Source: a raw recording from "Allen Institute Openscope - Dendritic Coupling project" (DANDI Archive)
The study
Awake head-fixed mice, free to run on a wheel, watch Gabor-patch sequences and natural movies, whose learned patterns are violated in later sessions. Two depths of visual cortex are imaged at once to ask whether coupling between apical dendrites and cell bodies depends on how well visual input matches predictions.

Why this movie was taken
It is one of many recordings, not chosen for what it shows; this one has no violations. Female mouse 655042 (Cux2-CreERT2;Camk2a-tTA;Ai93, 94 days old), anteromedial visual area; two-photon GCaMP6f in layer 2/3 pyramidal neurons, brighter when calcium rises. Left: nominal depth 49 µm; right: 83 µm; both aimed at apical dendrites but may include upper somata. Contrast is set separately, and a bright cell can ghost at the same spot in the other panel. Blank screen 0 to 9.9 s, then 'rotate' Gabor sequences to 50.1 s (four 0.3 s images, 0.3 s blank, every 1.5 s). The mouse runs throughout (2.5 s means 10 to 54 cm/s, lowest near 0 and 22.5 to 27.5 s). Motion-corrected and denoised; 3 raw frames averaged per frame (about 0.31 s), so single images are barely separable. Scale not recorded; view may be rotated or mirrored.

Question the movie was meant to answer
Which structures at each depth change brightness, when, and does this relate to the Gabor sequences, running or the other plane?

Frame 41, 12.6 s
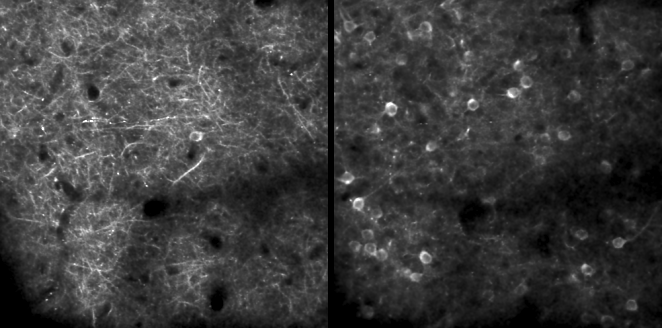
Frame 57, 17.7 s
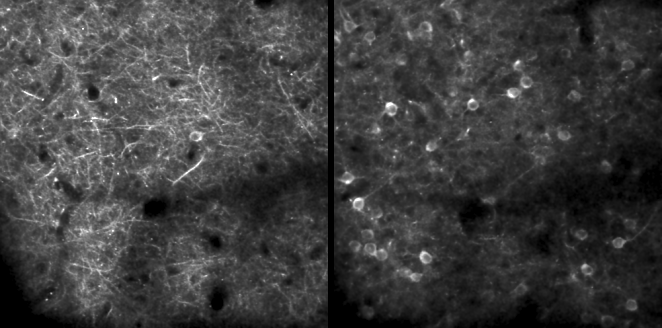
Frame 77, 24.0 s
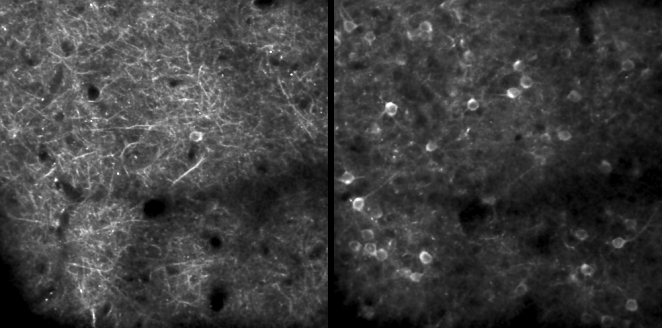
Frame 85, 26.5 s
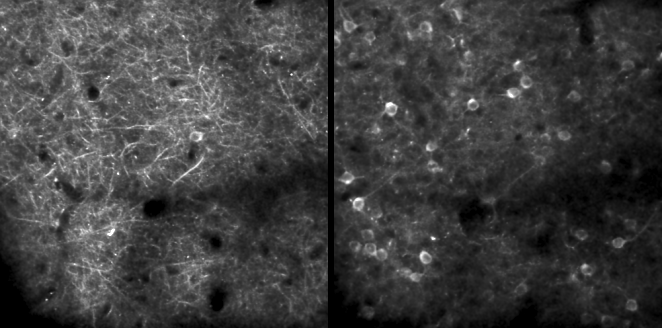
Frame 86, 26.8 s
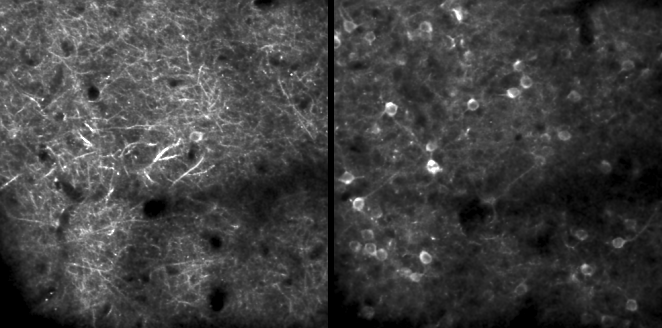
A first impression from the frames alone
A large tuft fills four times with no in-focus soma, while its deeper process leads to a hazy soma-wide patch. Seen: the same set of layer 1 pieces brightens near 10.7, 17.7, 30.3 and 41.0 s. Each time a deeper process with a bright tip rises with it and runs into a blurred patch about as wide as a soma, clearest at 29.9 and 41.0 s. No sharp soma follows, and the lobed cell nearly beneath is fading during the last two events. Known: tuft events without somatic spikes are reported to be rare in layer 5 of visual cortex. Inference: the patch is probably the top of the parent cell just below focus, so this may be ordinary coupling. If that cell stays silent, it is a repeated isolated tuft event.

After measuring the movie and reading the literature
Layer 1 branches fire with their deeper trunk
A branched dendrite near the brain surface lit up four times without a visible cell body, but in a second recording of the same spot four days later a thin trunk at 150 µm, beneath the hazy patch, lit up in 11 of 12 of its events, so it probably belongs to a normally coupled neuron whose cell body was never in view.

What could not be tested comes first. No soma was seen, the 83 and 150 µm planes were never recorded together, and no z-stack was available. Somatic firing is therefore an inference, from one neuron in one mouse.

The four tuft events are real. Crossbar, left arm, long branch and separate pieces brighten together at 10.7, 17.7, 30.3 and 41.0 s. A map requiring a rise in all four finds nine layer 1 blobs and one deeper blob, the oblique process; shifted timings find none. The hazy patch rises in four of four. No in-focus soma joins, and the lobed cell is fading in the last two.

Two details change. The patch is 6.5-9 px across, less than 10.8-13.5 px for three somata at 150 µm. And the patch is not locked to the tuft: of its seven peaks only four are tuft events, and at frames 40-41 it brightens while process and long branch stay flat. Outside the four events branch and patch correlate only 0.10.

The strongest evidence is a movie of the same field four days later, with a second plane at 150 µm. There a 4 px spot about 3 px from the patch position follows the layer 1 pieces: correlation 0.90, 11 of 12 tuft peaks and 11 of 12 trunk peaks matched. Chance matching averages 2.9 and never exceeds 7; each piece alone also exceeds its own null. Laying the first movie's pieces over the later correlation map, the best fit of all shifts is exactly the independently measured field shift. That supports the same cell, though crossbar, arm, p1 and p2 individually do not, and a whole-pattern template reached only 0.21.

A spot this small is a trunk in cross-section. I infer that the patch is this trunk, perhaps near a branch point, with the soma deeper. Ordinary coupling is favoured, as the first reader suspected; the patch as soma top is not. Averaging to 0.31 s hides the order of tuft and trunk, and denoising may blur them together, but neither explains matching pieces four days apart.

The nearest opened paper, PMC6974354, reports coupled tuft-wide events with rare branch-specific ones in layer 5 of V1. What is left is one layer 2/3 example in area AM, and one partial event that an overlapping structure could explain. Gabor phase and running cannot be tested with four events.

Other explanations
1. Patch is the top of the parent soma just below 83 µm (first reader). For: blurred, widens down the process. Against: narrower than somata measured at 150 µm, and a thin co-active trunk lies at the same xy at 150 µm. No same-plane size test. About 12%.
2. Isolated tuft events with a silent soma. For: 0 in-focus somata join; one weak unmatched tuft peak (frame 17). Against: the patch rises in 4 of 4 main events, the deep trunk in 11 of 12 later ones. Trunk calcium does not prove somatic spikes. About 12%.
3. Pieces belong to several co-active neurons. For: unequal scaling; crossbar, arm, p1 and p2 do not follow the trunk later, though focus may differ. Against: four-of-four coincidence with 0 blobs at shifted timings and the rigid-shift test. About 10% for p5-p9; open for crossbar, arm, p1, p2; likely for p3, p4, p10.
4. Acquisition or processing artefact. Crosstalk: no same-xy ghost. Saturation at most 0.13%, no duplicate frames. Averaging three frames (0.31 s) hides order and onset and can merge separate events; denoising could blur patch and process together in time, but could not place matching pieces in a movie four days later. Shrinking to 328 px and one excerpt limit size and counts. Under 3%.
5. Driven by Gabor phase or running. Phases 0.82, 0.25, 0.86, 1.08 s; four events cannot test it.

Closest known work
Nearest: PMC6974354 (opened): in L5 V1 tufts almost all distal events appear in proximal compartments, at least 40% of somatic transients attenuate towards the tuft, branch-specific transients are under 3%. Same: tuft-wide events with a trunk partner. Differs: L5, V1, GCaMP6s, identified cells; here L2/3, AM, no soma. Left as new: one example in L2/3 of AM, found again after four days, and one unexplained partial event.
PMC10860604 (opened): mixed evidence on L2/3 coupling, calls for multiplane imaging.
PMC10192216 (opened): same mouse line; warns of vertically traversing dendrites and independently active segments.
PMC8979587 (opened): in L2/3 cells bAP calcium fails in some branches but not sisters; whole-cell recordings, not awake imaging. Possible mechanism for frames 40-41, untested here.

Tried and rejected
- First right-panel ROIs were misplaced by about 10 px; remeasured in checks.
- MAD z-scores of median-filtered traces are inflated (many residuals near zero), so raw amplitudes and shift nulls are given.
- Soma widths at 83 µm unreliable. Patch FWHM by angle is contaminated by the process at frames 57, 62, 131; perpendicular profiles used.
- Whole-pattern template scored only 0.21 in the later session and its best frame was not clearly an event; this went against identity and led to the piece and rigid-shift tests.
- Search for a separate soma in the glow landed on an unrelated structure.
- Last literature search refused, budget spent; Smith 2013 and Kerlin 2019 were seen only as citations.

